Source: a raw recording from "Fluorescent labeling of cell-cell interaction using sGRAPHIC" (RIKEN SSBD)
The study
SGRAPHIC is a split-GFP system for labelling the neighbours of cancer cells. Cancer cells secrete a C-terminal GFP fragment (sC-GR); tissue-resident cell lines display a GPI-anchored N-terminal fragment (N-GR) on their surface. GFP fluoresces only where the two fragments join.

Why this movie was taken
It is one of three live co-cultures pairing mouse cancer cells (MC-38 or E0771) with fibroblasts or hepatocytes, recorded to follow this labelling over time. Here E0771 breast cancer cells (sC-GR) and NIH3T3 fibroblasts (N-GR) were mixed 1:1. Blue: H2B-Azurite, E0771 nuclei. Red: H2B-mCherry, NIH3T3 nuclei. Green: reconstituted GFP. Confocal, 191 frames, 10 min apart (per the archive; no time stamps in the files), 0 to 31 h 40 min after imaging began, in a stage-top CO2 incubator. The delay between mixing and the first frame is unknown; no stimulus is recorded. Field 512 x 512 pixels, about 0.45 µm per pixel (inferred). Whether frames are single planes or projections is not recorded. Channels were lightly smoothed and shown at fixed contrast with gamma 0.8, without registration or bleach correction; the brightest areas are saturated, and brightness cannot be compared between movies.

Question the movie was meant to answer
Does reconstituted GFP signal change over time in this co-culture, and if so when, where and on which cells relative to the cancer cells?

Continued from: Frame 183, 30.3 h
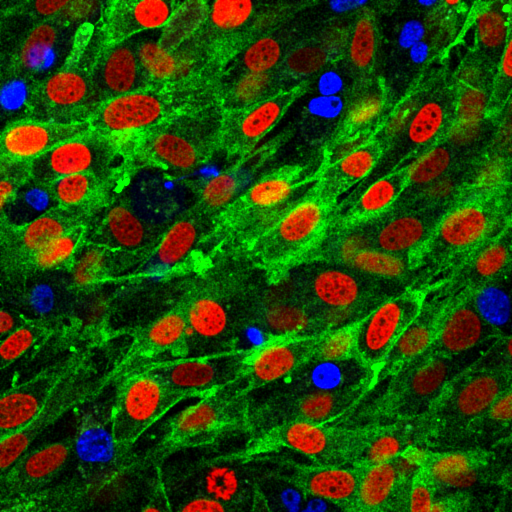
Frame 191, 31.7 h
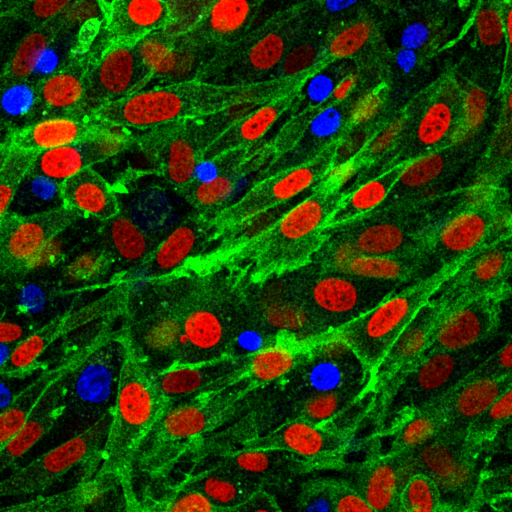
The fibroblasts end the recording still dividing and reshaping labelled membrane, with no clear late GFP gain. The lower prometaphase fibroblast aligned its chromosomes by 30.8 h, separated them by 31.2 h and now has two interphase-like nuclei: roughly an hour from ring to daughters.

A large E0771 cell crawled about 28 µm, mostly after 30.5 h, along a labelled fibroblast. Its surroundings stayed GFP-poor while the fibroblast kept a sharp border against it, fitting cancer cells that lack N-GR. Its granules travelled ahead of the nucleus, supporting a cytoplasmic, probably autofluorescent origin.

The two nuclei from the irregular E0771 division parted from 30.7 h and stood clearly apart by 31.0 h, so failed cytokinesis looks less likely. Another E0771 nucleus faded, then returned sharply by 31.5 h, showing that disappearance need not mean death. The body apparently left by the large central E0771 cell is now round, granular and GFP-poor, still without a clear nucleus about nine hours after its chromatin condensed; arrest, death or defocus remain unresolved.

Overall, most label accumulated on fibroblasts in the first half, with a smaller second rise at about 20-22.7 h and then a fluctuating plateau; local brightening mostly followed membrane movement rather than new cancer-cell neighbours.

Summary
E0771 cells secrete sC-GR, and NIH3T3 fibroblasts capture it on surface-anchored N-GR, where the joined halves fluoresce. At 0.0 h GFP was near baseline. Cancer cells flattened into the fibroblast layer mostly within 2 h; diffuse signal became clear from about 2.2 h and resolved into fibroblast outlines and processes by 5-8 h. Label rose steadily until about 13 h, stepped up again at 15-16 h, then stayed level to 19.5 h. A second rise of roughly a quarter followed at about 20-22.7 h across the whole field; mCherry brightened less, so focus probably explains only part. Afterward average GFP swung up and down without a clear trend. Spreading, retracting and crowding membrane, and focus, made bright regions appear or disperse within 10-30 min. That is probably too fast for new chromophores, which in another split GFP took about 5-6 h to mature fully (PMC6342966).

E0771 cells crawled tens of micrometres through the layer, generally inside GFP-poor gaps that fibroblasts often refilled. Both cell types divided. One fibroblast stayed bright after its cancer neighbour left by 13.2 h, consistent with stable complexes recording past exposure.

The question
The movie answers partly. It clearly shows reconstituted GFP increasing, from near absent at 0.0 h to widespread by 13.2 h, with a smaller gain at 20-22.7 h. The signal lies on fibroblast bodies and processes. From about 8 h, membrane within 5 µm of E0771 nuclei was usually a quarter to a half dimmer than expected by chance, as expected for cancer-cell bodies lacking N-GR.

Beyond that dark zone, GFP did not consistently fall with distance: a slight surplus 10-20 µm from E0771 nuclei at 5.5 h did not last, and fibroblasts more than 30 µm away became as bright or brighter. Arriving E0771 cells did not quickly gain bright fibroblast rims. Diffusing sC-GR would explain this, but cancer-cell bodies are unlabelled, N-GR levels are unknown, and focus, saturation and missing single-culture controls prevent measuring the range of labelling.

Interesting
1. One fibroblast nucleus was dented twice, at 17.0-18.5 h and 23.2-24.5 h, each time with a GFP-lined arc or ring in or beside the notch, and recovered both times. A vacuole or membrane fold may press on it. The association is fairly clear; the cause is a guess. Test with z-stacks, a membrane dye and an endocytic tracer.

2. One E0771 cell held a metaphase plate for about two hours, left a chromatin fragment off it at 27.0-27.2 h, divided at 27.3 h, and formed two nuclei with small Azurite bodies by 28.7 h. Missegregation with micronuclei is likely. Another condensed at 22.8 h and showed no anaphase; a hazy, GFP-poor body apparently left by it remained at 31.7 h. These are two cells. Test with centromere and lamin staining and z-stacks, counting divisions with and without fibroblasts.

3. A compact upper-left fibroblast's nucleus shrank from about 130 to 15 µm² between 14.2 and 17.0 h and then vanished, but its GFP-bright, hole-filled outline persisted to 31.7 h. Death is probable, not proven. Label outliving its cell would make neighbour calls misleading. Test with a viability dye and z-stacks, then sort the labelled material to check for nuclei.

